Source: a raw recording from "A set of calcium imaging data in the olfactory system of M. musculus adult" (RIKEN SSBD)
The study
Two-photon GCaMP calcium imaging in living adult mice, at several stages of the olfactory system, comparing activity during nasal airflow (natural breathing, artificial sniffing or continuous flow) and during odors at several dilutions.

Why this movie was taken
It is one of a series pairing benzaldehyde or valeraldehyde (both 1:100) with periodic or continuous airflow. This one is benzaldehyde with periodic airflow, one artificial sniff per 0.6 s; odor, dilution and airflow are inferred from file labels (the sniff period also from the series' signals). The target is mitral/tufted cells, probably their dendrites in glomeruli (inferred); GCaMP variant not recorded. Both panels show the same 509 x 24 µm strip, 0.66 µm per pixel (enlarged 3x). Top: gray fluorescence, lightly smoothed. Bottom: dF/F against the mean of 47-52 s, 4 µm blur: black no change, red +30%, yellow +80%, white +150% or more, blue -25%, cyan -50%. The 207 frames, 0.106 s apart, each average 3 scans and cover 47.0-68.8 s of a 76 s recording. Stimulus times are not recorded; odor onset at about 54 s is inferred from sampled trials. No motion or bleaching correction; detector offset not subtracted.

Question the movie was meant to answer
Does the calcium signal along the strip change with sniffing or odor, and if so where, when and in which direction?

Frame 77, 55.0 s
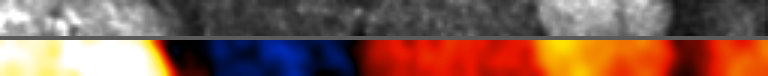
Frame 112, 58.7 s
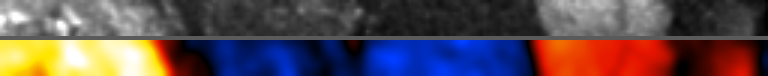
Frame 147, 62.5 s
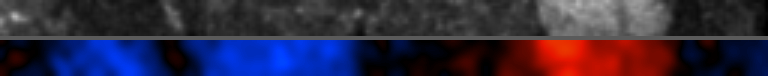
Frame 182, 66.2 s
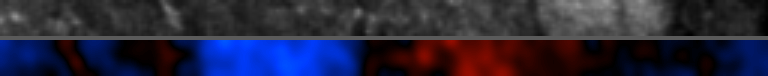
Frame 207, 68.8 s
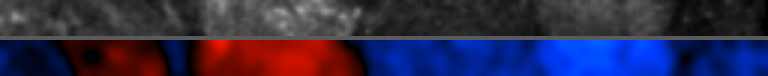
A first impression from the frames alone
After odor, the weak stretch returns in two upward steps and ends above its starting level. The kymograph shows a flat undershoot of about 10-20% after the collapse near 61.0 s. It ends almost at once near 64.4 s, and a second rise near 66.4 s lifts the stretch to about 10% above its mean. Adaptation or calcium clearance would be expected to relax smoothly. A staircase looks more like a shared switch of state in one glomerulus's tufts, such as external tufted cell bursting regained, tonic inhibition released, or bistable mitral/tufted excitability. The mechanism is inference, and one trial cannot exclude a small focal shift.

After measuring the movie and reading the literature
One glomerulus recovers unevenly after odor, ending high
In one of six recordings, one cluster of nerve endings in a mouse's smell centre dipped below its resting signal after an odor and climbed back in two uneven jumps to slightly above rest; the other five did not show this, and whether it was a true stepwise switch or a gradual recovery with ordinary flickers cannot be decided.

One olfactory-bulb glomerulus (x=60-160 px), presumably filled with mitral/tufted dendrites, responds massively to benzaldehyde. When that response collapses near 61 s, its calcium signal drops below rest. The question is how it returns.

First, what counts against the reader's idea. The pattern is in 1 of 6 movies, and the one other benzaldehyde/periodic trial does not repeat it: it lingers near -7%, rises briefly near 66.3 s and ends at -1%. The tests that would establish a state switch (many repeats, full scan rate, stimulus traces, pharmacology) could not be run. The matched shape test, smooth recovery plus real baseline noise, is borderline (p=0.05), and the statistic is low for a genuine two-step trace.

The description itself is accurate. The signal is -12 to -14% until 64.2 s, about -1% from 64.4 to 66.2 s, then about +7%. Both rises span the glomerulus, in dF/F and in the separately rendered gray panel. The thin process does not follow, though a few neighbours show small changes. Landmarks are still; axial motion is untestable. Averaging three scans could shape an edge but not create two-second levels. 'Above start' rests on the 47-52 s reference, because earlier recording is missing.

Is it a staircase? The sharp edge at 66.37 s coincides with a sniff upstroke in the next glomerulus, so it is partly an ordinary transient, and the signal then decays and re-fires. The edge at 64.36 s has no such partner. Resting transients are as fast and as large as either step. On the other side, a smooth recovery rarely imitates the trace, the last four cycles exceed every baseline cycle in six movies, and sniff locking returns at its normal phase only after 66.4 s. That last point overturned my first reading of gradual regrowth. A comparison with bare baseline segments, which seemed to abolish the steps, was not a matched test and is set aside.

A rise near 66.4 s may recur in some movies, but the evidence is weak and could be biology or rig.

The nearest work I opened reports glomerulus-wide ongoing fluctuations (PMC13116878); mitral burst/silence switching is also known, as are inhibited and OFF glomeruli. I found no report of stepwise recovery after odor, but the likely source paper was not accessible.

I put suppression easing, with returning transients, at about 60%, and a shared switch at about 20%. The uneven recovery is seen in one glomerulus in one trial; its cause is untested.

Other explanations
(1) Shared state switch of the glomerulus's tufts (bistability, tufted bursting regained, inhibition released): about 20%. For: rise together across sub-bands, BIC better by 13, normal-phase sniff locking back only after 66.4 s. Against: 1 of 6 movies, no repeated levels or times, step statistic low for a true two-step trace. (2) Rig or airflow event near 66.4 s giving the second rise: about 10%. For: rises near then in 131 and 133, small rise at 353-363 px. Against: absent in 134, later in 135, most glomeruli unchanged; no stimulus trace. (3) Focus or lateral motion: about 5%. Landmarks static, thin process unchanged; an axial shift cannot be tested on one plane. (4) Release from lateral inhibition: about 5%. 540-670 px declines meanwhile, but smoothly, without a step at 66.37 s (-0.1), and it declines in 131 without this staircase. Simple calcium clearance cannot explain a rise from below baseline (inference).

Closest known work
Nearest opened, in passages: PMC13116878, ongoing calcium fluctuations and functional unity of individual glomeruli in awake mice; same unit and kind of fluctuation, no post-odor recovery. What is left as new is one trial of two-stage recovery to above rest. PMC4254087 (passages opened): rat mitral cells switch between long bursts and silence, cites Heyward 2001 bistability; bursts are about 100 s and asynchronous between adjacent cells, unlike the shared rise within seconds here. PMC8982644 (passages opened): mitral bursts, silent periods and rebound in slices; no odor recovery. PMC8059884 (passages opened): suppressed M/T calcium usually parallels reduced glutamate; during odor. PMC3578271 (passages opened): glomerular inhibited and OFF responses; transient at offset, not 3.5-5.5 s later. PMC3610170 (passages opened): offset responses explained by sniff bursts in awake mice; airflow here is artificial. PMC6597857 (passages opened): M/T baseline fluctuates under artificial inhalation. PMC6762867 (Heyward 2001): not openable.

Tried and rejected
Line, exponential, sigmoid, one- and two-step fits; AR1 and phase-randomised nulls with a two-step positive control. Comparison with bare baseline segments (0.13-0.32 versus 0.22) looked as if it removed the significance, but those segments contain no recovery and 5 of 6 fit an up-down or down-up pair, so I no longer rely on it; the matched null gives p=0.05. My earlier reading that sniff locking regrows steadily failed its noise-floor and phase check. Cross-trial alignment; step phases 0.41 and 0.76 cycle, 3.35 cycles apart, so no common inhalation phase. Odor-offset detection in 133 is unreliable. Processing: each frame averages 3 scans, which can sharpen or blur an edge by about 0.1 s but not make levels lasting 2 s; the 4 um blur links adjacent sub-bands; an un-subtracted detector offset scales dF/F; no bleaching correction would bias the end downward. 'Above start' depends on the 47-52 s reference, and the earlier 47 s of recording were not available. Not runnable: full 28 Hz scans, stimulus and sniff traces, more repeats, axial-motion channel, drugs.

